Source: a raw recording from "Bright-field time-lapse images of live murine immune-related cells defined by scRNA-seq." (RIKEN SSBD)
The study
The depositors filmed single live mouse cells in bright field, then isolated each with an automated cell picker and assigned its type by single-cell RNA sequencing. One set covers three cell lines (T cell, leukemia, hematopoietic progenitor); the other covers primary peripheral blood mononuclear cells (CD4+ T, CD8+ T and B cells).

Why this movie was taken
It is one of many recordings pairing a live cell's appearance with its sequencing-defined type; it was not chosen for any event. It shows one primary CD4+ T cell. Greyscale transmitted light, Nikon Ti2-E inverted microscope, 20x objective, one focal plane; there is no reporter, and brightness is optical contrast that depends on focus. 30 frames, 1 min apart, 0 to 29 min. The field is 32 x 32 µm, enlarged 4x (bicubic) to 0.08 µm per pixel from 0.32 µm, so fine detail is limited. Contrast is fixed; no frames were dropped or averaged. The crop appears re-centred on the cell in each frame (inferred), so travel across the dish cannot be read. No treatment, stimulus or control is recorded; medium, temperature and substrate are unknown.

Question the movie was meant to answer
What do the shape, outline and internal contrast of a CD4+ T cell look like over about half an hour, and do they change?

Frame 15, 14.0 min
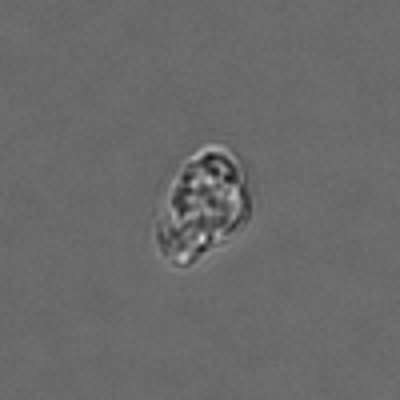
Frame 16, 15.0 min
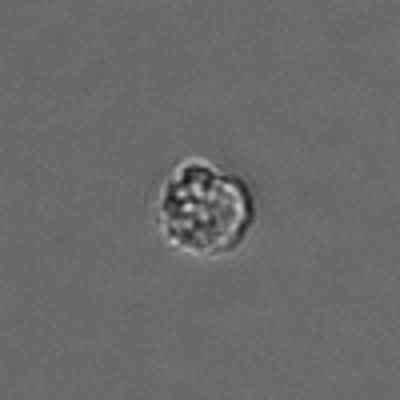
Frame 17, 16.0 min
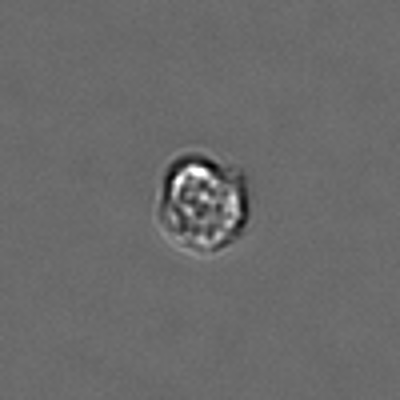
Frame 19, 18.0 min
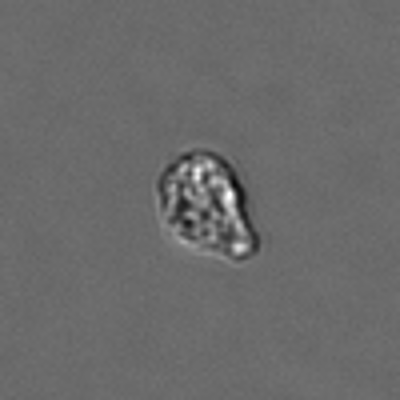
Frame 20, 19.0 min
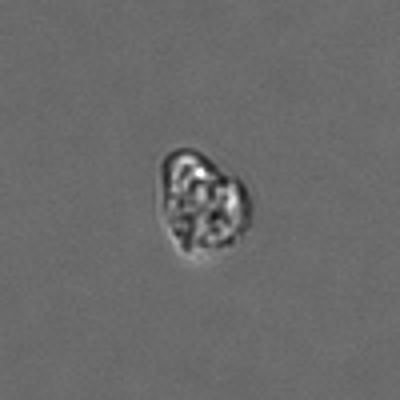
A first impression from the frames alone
The dome end keeps one general direction for about 14 min and seems to swing slowly back and forth. Frames: the notes credit this end with persistence only from 19 to 24 and 26 to 27 min. A cap or dome already points in roughly the same direction at 14-16 min, and a refracting cap remains on that side at 25 and 28 min. The 17 and 18 min frames show no separate dome, though the broad end at 18 min faces the same way. By eye, its direction drifts one way by roughly 60 degrees from 20 to 25 min, with a small reversal, then turns back by about 30 degrees per minute through 26, 27 and 28 min. Inference: free tumbling should scatter the direction, so the cell is more probably held at one point, or a cortical polarity bias turns slowly around it. This gives longer-lived order beneath apparently erratic shapes.

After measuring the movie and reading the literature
T cell bump points one way while drifting
For about a quarter of an hour, the bump on one shape-shifting mouse T cell kept pointing roughly the same way, backwards along a path that three other filmed cells also followed, but the one other cell with large bumps did not keep its bump at the back, so a link with the drift is only a suggestion.

What is there. In 1 of 6 cells, this CD4+ T cell, the dome, cap or knob points upward from 14 to 28 min: mean 102 deg, circular SD 22 deg, beyond 20,000 random sets and stable across segmentations. It swings from 85 to 140 deg between 20 and 25 min and returns to 65 by 28 min. The order is smoother than shuffled order (p 0.011, or 0.14 when the two domeless frames are included), and it is one excursion, not a rhythm. Without picking the dome, the longest radius still clusters (R 0.70, against 0.24 before 14 min). Fixed rim shading weakens the caps at 17 and 28 min, and outline similarity is also positive in rounder cells.

What could not be tested. Flow, adhesion, a rear marker and the uncropped field are missing, so cause is untested.

What it may mean. Contrary to the crop note, travel can be recovered: the faint background registers in all 29 steps, closing within one pixel. The cell moved 193 um, net down and right. Three of five other cells share that heading within 12 deg, one a round B cell, and neighbours stayed alongside two of them. This is common motion. The background is probably fixed to the camera, because shifts fall near whole pixels, so stage motion may contribute, and pinning to one spot is unlikely but not fully excluded.

The dome lies 14 deg from exactly backward along this motion. The comparison cuts both ways. In plate5_20, the only other strongly protrusive cell, elongated frames lie along the heading, but the longer end leans forward. A trailing dome is therefore 1 of 2, and only axial alignment is 2 of 2. The swing does not follow minute-to-minute heading. Tumbling is a weaker foil than claimed: with wall hindrance or higher viscosity, simulated Brownian rotation gives equal clustering in 17-41% of runs.

Commitment. I put 45% on a polarised cell whose axis was set or held by the drift, 30% on intrinsic polarity with an accidental match, 12% on slow passive rotation, 8% on a fixed or dragged tether, 5% on optics. Cropping does not rotate the image and nothing was averaged, so handling cannot create the direction, though one plane hides tilt and one frame per minute can hide a fast turn.

Print. The record is silent and no paper was found. The nearest opened source is PMC10651737, on T-cell uropods as wind vanes under imposed flow. Only a single-cell case without known flow is left as new.

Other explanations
1. Intrinsic polarity with a stable rear, its match to the drift accidental: about 30%. For: lasting T-cell uropods are known (PMC2808253); the swing is unrelated to heading; plate5_20 does not trail. Speed rose from 4.1 to 9.0 um/min as the shape polarised, but the round B cell of the same plate rose too, 6.8 to 9.8. No marker identifies the rear.

2. Slow passive rotation: about 12%. Calculated Brownian rotation for a 4-4.5 um sphere is 18-39 deg per min; R at least this high arises in 1-3% of free simulations, 17-41% with wall hindrance or higher viscosity. Observed rms step 19-27 deg. The premise that tumbling must scatter the direction is weak.

3. Held at one point (first reader): about 8%. The cell moved 193 um relative to the background; only whole-stage motion would rescue it. Speeds in the two plate7 movies correlate only 0.27, which argues against rigid stage motion if they were recorded together (unknown). A dragged tether is also possible.

4. Optics or segmentation: about 5% for the whole effect. Fixed shading is real and may make the caps at 16, 17, 25 and 28 min, but not protrusions above 1.2 um.

Projection, averaging, excerpting: single plane, no projection or averaging. A one-plane view hides tilt, so a dome rotating out of plane would be missed. Re-centred cropping removes travel but does not rotate the image, so it cannot create a direction. One frame per minute can alias a fast turn.

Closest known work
Nearest opened: PMC10651737 (review, passages read): T cells on ICAM-1 under imposed flow, with adherent front and detached uropod acting as a passive 'wind vane' (Valignat 2014, original not opened). Same: a T-cell end aligned with an external direction. Differs: adherent cells under controlled flow; here flow and adhesion are unknown and the dome points against the motion. What is left as new: one mouse blood CD4+ T cell, no recorded flow, dome held for about 14 min.

PMC2808253 (passages read): a stable uropod can dictate the migration axis; without microtubules it is transient and cells turn often. Same: a lasting rear. Differs: CXCL12-stimulated CCRF-CEM cells on ICAM-1.

PMC12148041 (passages read): rear actomyosin waves deform swimming fly fat body cells; cites T-lymphocyte swimming (Aoun 2020, PMC7499394, not openable). Differs: organism and cell size.

PMC3212573 (passages read): suspended Dictyostelium swim persistently at about 3 um/min with bumps travelling rearward. Differs: organism, moving bumps.

PMC6527389 (abstract only): CD4+ T cells crawl upstream or downstream according to ligand. Differs: crawling under shear.

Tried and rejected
- Trailing dome as a general rule: 1 of 2 protrusive cells; plate5_20's longer end leans forward.
- Regular oscillation: one swing and return only.
- Dome following each minute's heading: no significant correlation.
- Elongation driven by speed: r 0.30 and 0.31, weak.
- Background as a dish reference: whole-pixel residuals favour the camera; mosaics between movies gave no secure match (second peak nearly equal).
- Outline similarity as a stand-alone test: positive in rounder and shaded cells.
- First tracking run was limited to 25 px and clipped; replaced by a check.

